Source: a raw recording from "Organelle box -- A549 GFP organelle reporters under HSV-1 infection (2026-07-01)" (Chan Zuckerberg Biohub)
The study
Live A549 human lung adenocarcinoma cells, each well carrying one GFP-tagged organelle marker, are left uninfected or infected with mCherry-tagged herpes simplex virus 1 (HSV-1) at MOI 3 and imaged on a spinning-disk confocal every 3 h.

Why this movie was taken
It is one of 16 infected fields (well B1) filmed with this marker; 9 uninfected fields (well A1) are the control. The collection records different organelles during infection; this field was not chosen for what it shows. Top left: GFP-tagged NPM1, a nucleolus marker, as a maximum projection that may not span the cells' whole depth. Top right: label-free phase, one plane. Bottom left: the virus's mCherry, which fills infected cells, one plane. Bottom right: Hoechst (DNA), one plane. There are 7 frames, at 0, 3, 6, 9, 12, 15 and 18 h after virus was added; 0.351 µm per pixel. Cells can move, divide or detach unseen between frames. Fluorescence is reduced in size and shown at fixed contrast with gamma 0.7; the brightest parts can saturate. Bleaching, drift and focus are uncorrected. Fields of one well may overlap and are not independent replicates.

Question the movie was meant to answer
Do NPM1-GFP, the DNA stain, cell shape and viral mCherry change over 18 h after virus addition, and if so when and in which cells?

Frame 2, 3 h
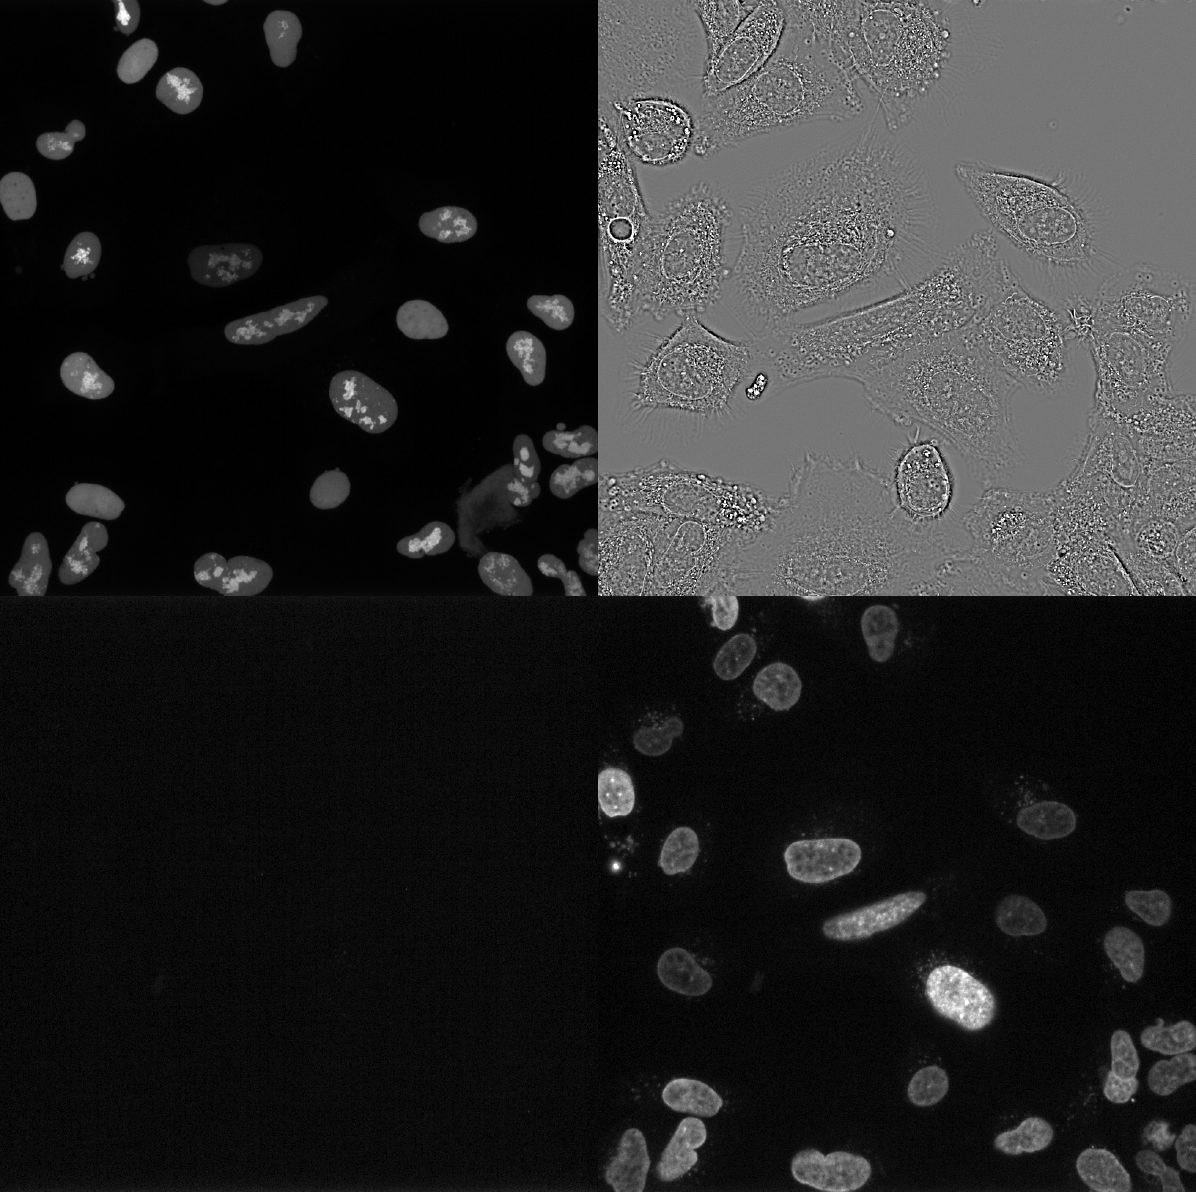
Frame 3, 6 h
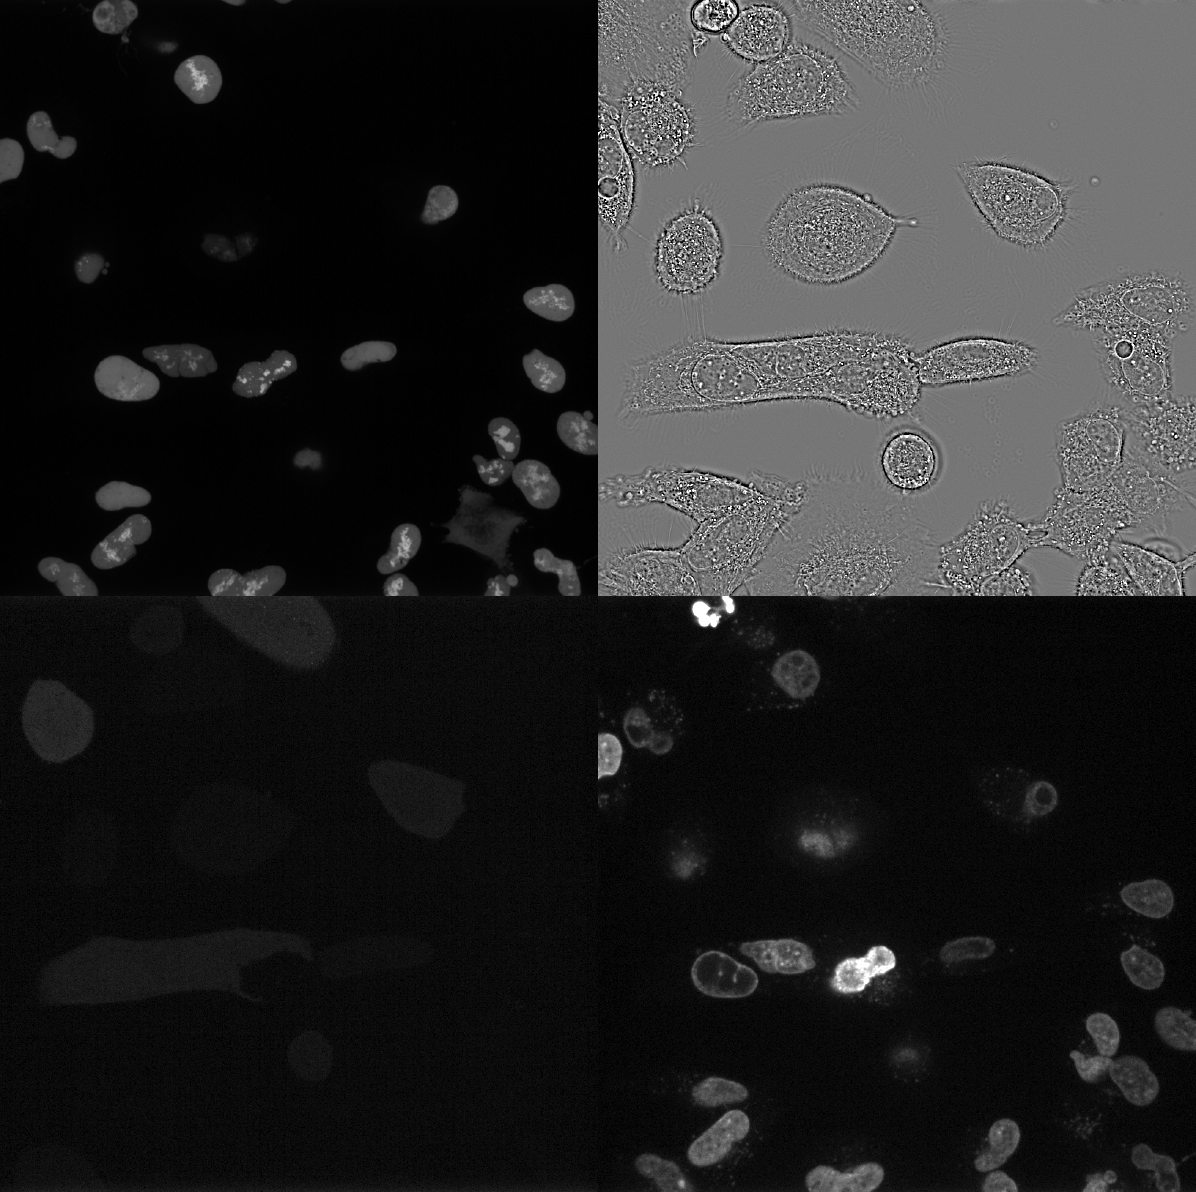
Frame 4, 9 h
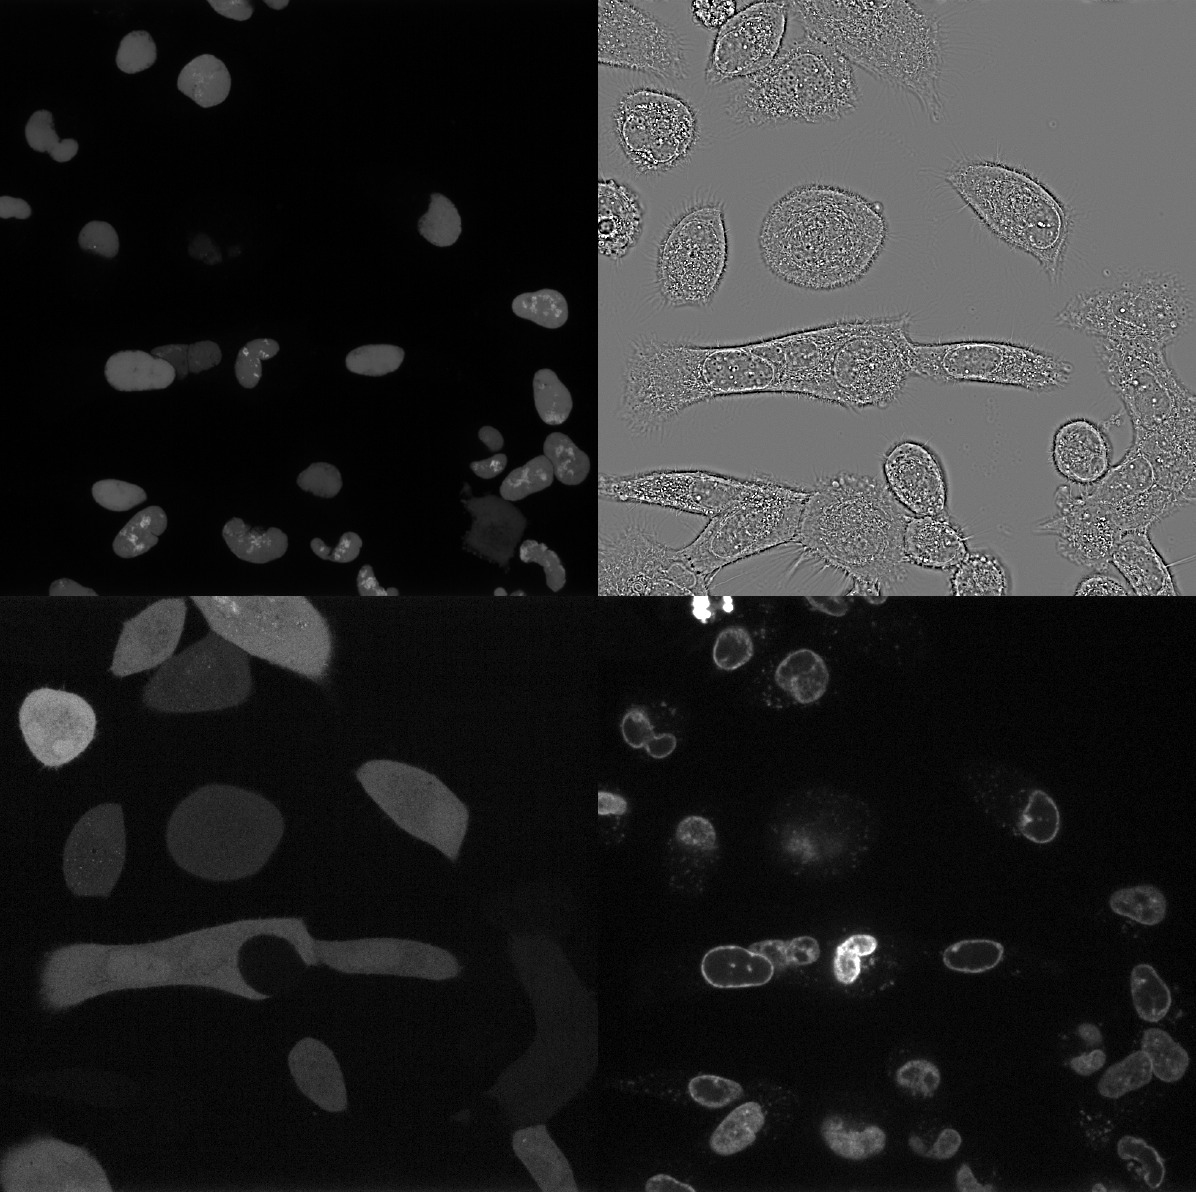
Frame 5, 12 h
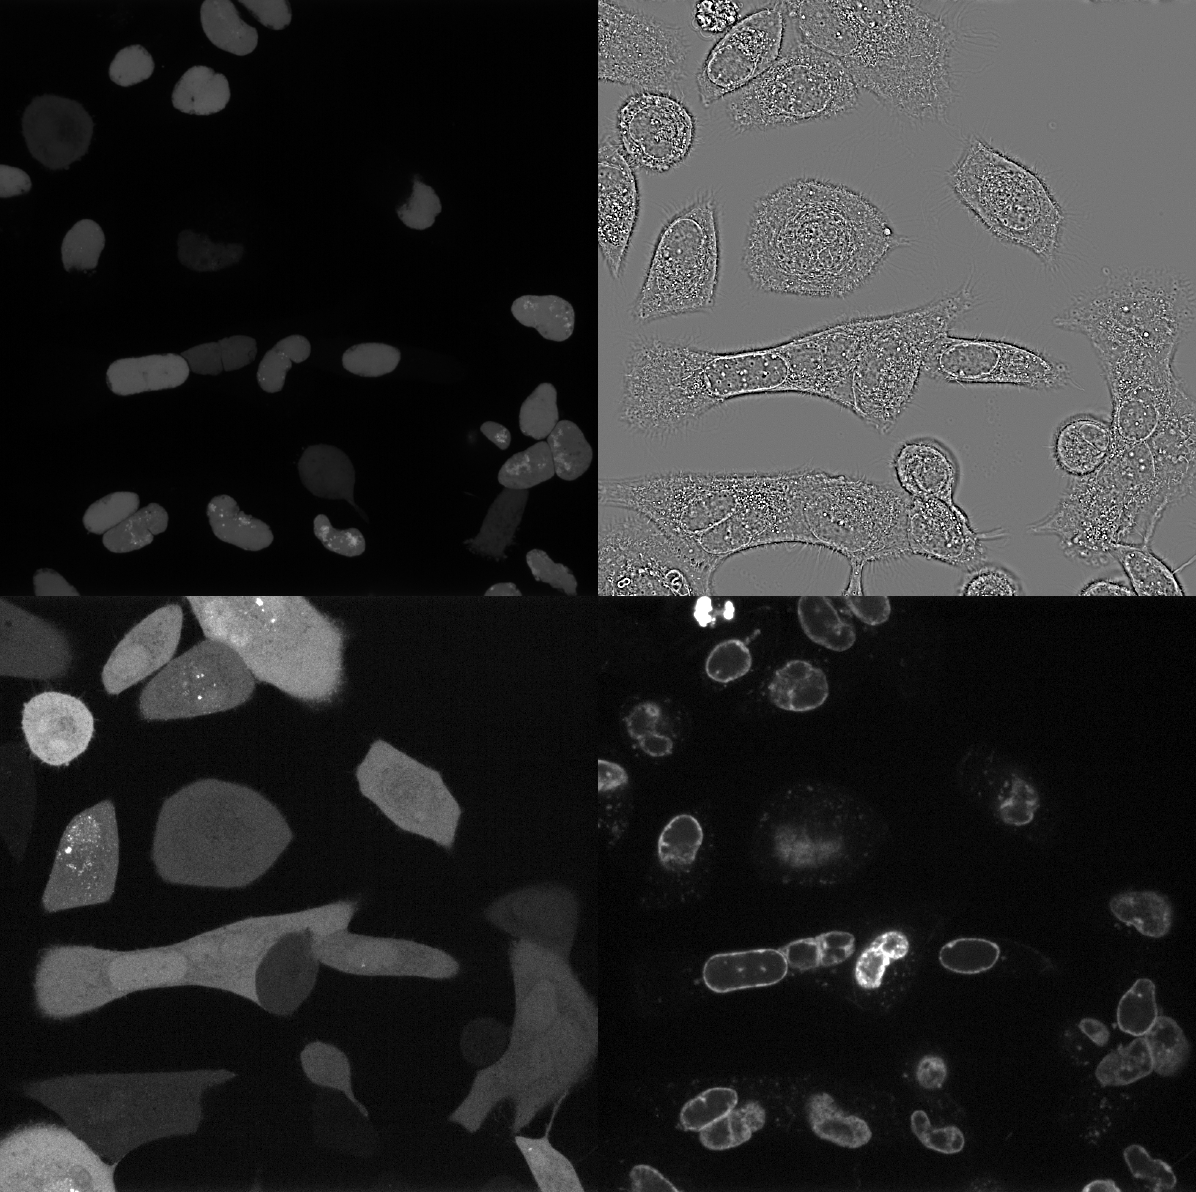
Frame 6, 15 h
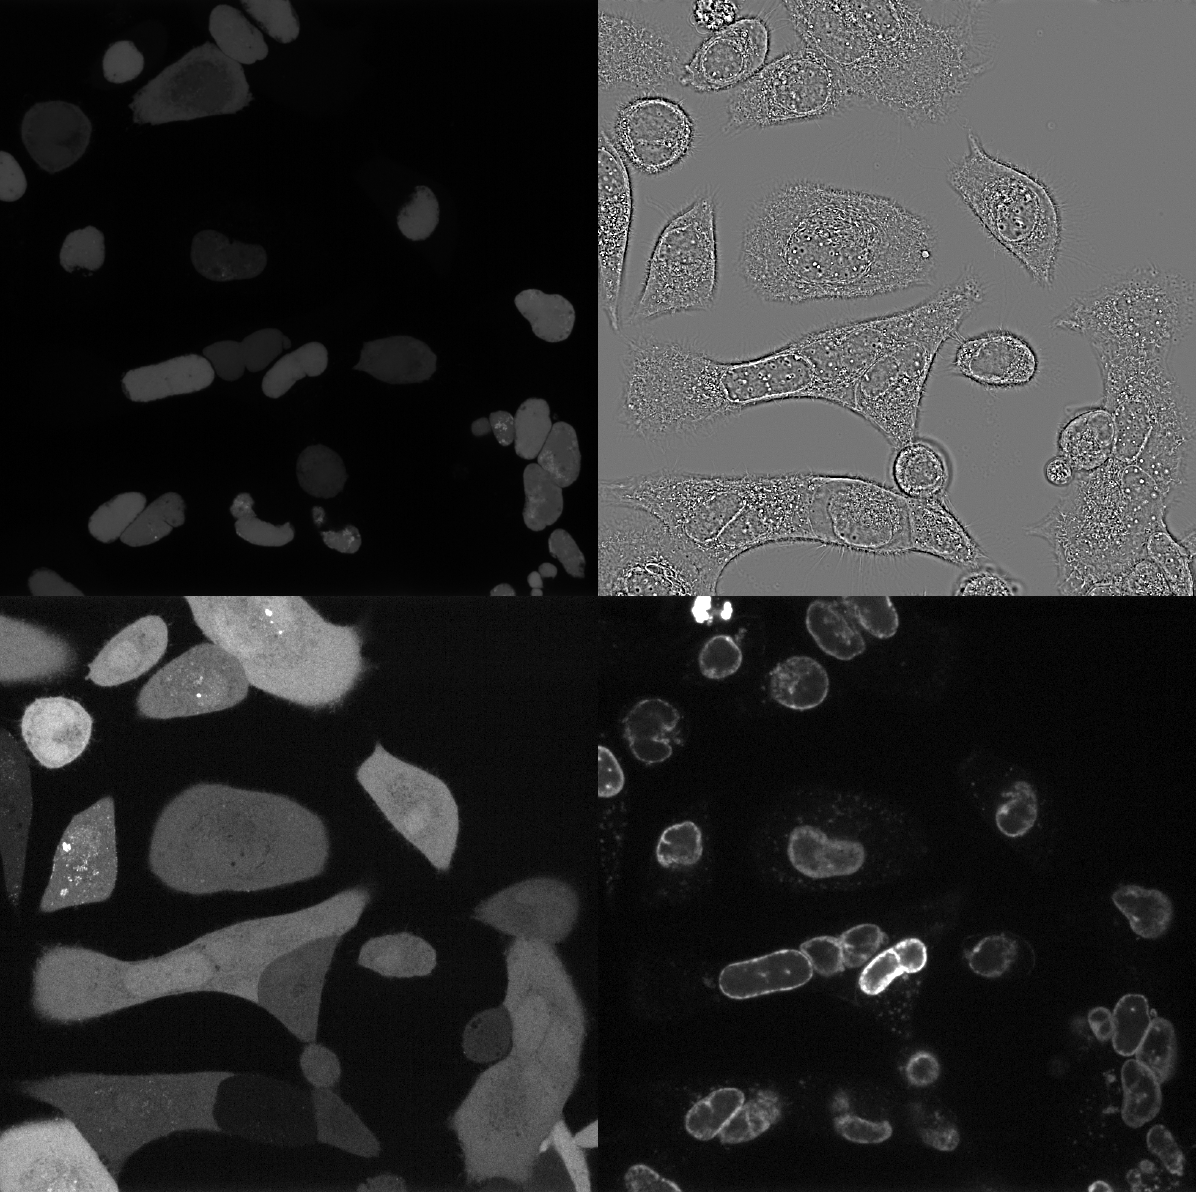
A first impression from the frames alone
Neighbouring infected cells appear to fuse, and nuclei in one shared cytoplasm remodel on different schedules. Two cells separate at 3 h share one evenly mCherry-filled body at 6 h. A lower-left pair with a border and unequal mCherry at 9 h is evenly filled at 12 h, and one body in the right-hand cluster holds several nuclei. At 6 h one nucleus of the central body is hollow while the other still has nucleoli; the lower-left pair repeats this at 12 h. HSV-1 fusion depends on viral glycoproteins, and extensive syncytia are usually linked to particular viral variants or cell types, so fusion here need not be routine. If real, the asynchrony suggests that remodelling depends on genomes or replication inside each nucleus, not only on diffusible cytoplasmic viral proteins.

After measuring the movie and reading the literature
Herpes-infected lung cells merge; nuclei change in turn
Small groups of herpes-infected lung cells very probably fuse, and in 5 of 6 merged bodies examined by eye the nuclei were for a while at different stages of viral remodelling although the virus's red marker was already even; separate cells with matched marker differ about as often.

The decisive tests (membrane dye, photobleaching, viral DNA in each nucleus) cannot be run on these data, so fusion is inferred and its consequence for nuclei is seen but not explained.

Some infected A549 cells stop being separate. Two central cells lie apart at 0 and 3 h and make one outline at 6 h, with mCherry flat along it. A third cell pressed against them stays dark behind a sharp edge, so contact can be told from continuity. A lower-left pair goes from a border at 9 h to an even body at 12 h, and three nuclei at right share one body from 9 h. With two bodies in field_B_1_2 and one in B_1_5 I count six, of which three show a before/after change. One of three extra infected fields had none. Controls look normal but cannot show fusion.

In five of six bodies, chosen by eye, nuclei were out of step under even mCherry. The central pair at 6 h has NPM1 contrast 1.32 and 2.27 at mCherry 37 and 36, and nearly matches by 9 h. In B_1_5 at 9 h one body holds 1.10, 1.16 and 3.03. The right cluster lasts longest: 1.10, 1.80 and 1.90 at 12 h, still 1.06, 1.26 and 1.38 at 18 h.

An un-picked test tempers this. Near, mCherry-matched nuclei differ at least 1.4-fold in 8 of 68 pair-frames, distant matched nuclei in 26 of 231. Sharing a body does not make nuclei more unequal than chance pairs; discordance is concentrated by 9 h (7 of 16 pairs) and nearly gone from 12 h (1 of 52). The test misses some laggards and counts some fragmented nuclei.

The step to "genomes inside each nucleus" goes beyond the evidence. In the lower-left pair the gap was wider before sharing (1.07 and 2.66) than after (1.06 and 1.55), so it was carried in from cells infected at different times, a known asynchrony (PMC7948757). Even mCherry says nothing about viral proteins that bind in a nucleus, and UL24 alone disperses B23 (PMC3019417). Only the right cluster, where nuclei were similar at 6 h and then diverged, argues the other way.

Artefacts: the maximum projection could superimpose nuclei, but these lie side by side. Single-plane mCherry could hide overlap. Hoechst rim depends on focus and differed already at 0 h; NPM1 contrast is a within-nucleus ratio, but some nuclei had low contrast before mCherry appeared. Three-hour sampling makes every lag approximate.

Small HSV-1 polykaryons in human epithelial cells are long described (PMC7767094), so no syncytial variant is required. What is left as new is the live per-nucleus timing, from one well.

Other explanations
1. Remodelling depends on genomes, replication or retained proteins inside each nucleus (first reader): about 20-25% as main cause. For: right cluster, 1 body, diverging under even mCherry for up to 9 h. Against: no viral DNA or ICP8 label; no excess discordance in shared bodies; lower-left difference predates sharing; UL24 alone can disperse B23/NPM1 (PMC3019417).

2. Separate overlapping or packed cells with matched mCherry: about 8%. For: single mCherry plane; matched levels arise by chance in 235/2866 distant pairs. Against: 97/167 near, continuous pairs match (inflated by split nuclei); 68/172 after requiring a GFP gap (no continuity condition in that denominator); levels persist over frames.

3. Binucleate cells from failed division: excluded for the central pair, separate at 0-3 h. Likely for two of three nuclei in the concordant B_1_2 body, already twinned at 3 h, and possible in some automatic pairs.

4. Narrow bridges: possible at first even frame; single outlines favour full fusion.

5. Baseline NPM1 difference rather than infection stage: contributes in some. Lower-left leader contrast was 1.71 at 0 h and 1.21 at 3 h, before mCherry; the low-contrast B_1_2 nucleus was 1.22 at 6 h, with mCherry only 7. In controls contrast below 1.5 is uncommon (0-3 nuclei per frame of 26-55).

6. Focus: affects Hoechst rim (1.51 against 0.62 already at 0 h in the central pair).

7. Fusion not caused by virus: unlikely, not excluded.

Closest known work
NEAREST, opened: PMC7767094 (passages), review. HSV-1 primary isolates cause limited fusion with small polykaryocytes of no more than ten nuclei in human epithelial cells; laboratory variants cause extensive syncytia. Same: small polykaryons. Left as new: live, per-nucleus staging of NPM1 and DNA inside one body, in 5 of 6 bodies.

PMC3019417 (opened): UL24 necessary and sufficient for B23 (NPM1) redistribution. Same: NPM1 dispersal. Differs: no syncytia.

PMC10535440 (opened passages): UL24 mutants form syncytia; UL24 redistributes B23. Differs: mutants, plaques; no per-nucleus timing in passages read.

PMC7948757 (opened passages): HSV-1 dual reporter; asynchrony between cells. Differs: not nuclei within one syncytium.

PMC13556964 (opened passages): syncytium-forming HSV-1 review. Differs: no nuclear staging in passages read.

PMC5378911, PMC5473834 (abstracts only): host chromatin pushed to the nuclear edge. PMC10892784 (abstract only): hyperfusogenic gB strain ANG.

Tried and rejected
- Un-picked test of within-body discordance: no excess over distant matched nuclei (8/68 against 26/231). This went against any claim that syncytia are specially asynchronous; the novel probability was lowered from 0.2 to 0.15.
- Automatic mCherry continuity count: inflated by split nuclei; coincidence check only.
- field_B_1_9 lower pair (nuclear mCherry 194/485 at 15 h, 449/583 at 18 h) still shows a border; rejected. Its other even pairs include a fragmented nucleus.
- Laggard against other nuclei test: circular.
- Tracking B_1_5 nuclei 6 to 9 h: identities uncertain.
- Literature searches for per-nucleus asynchrony in herpesvirus syncytia found no matching report; shallow (titles and abstracts, open subset). All ten searches used.

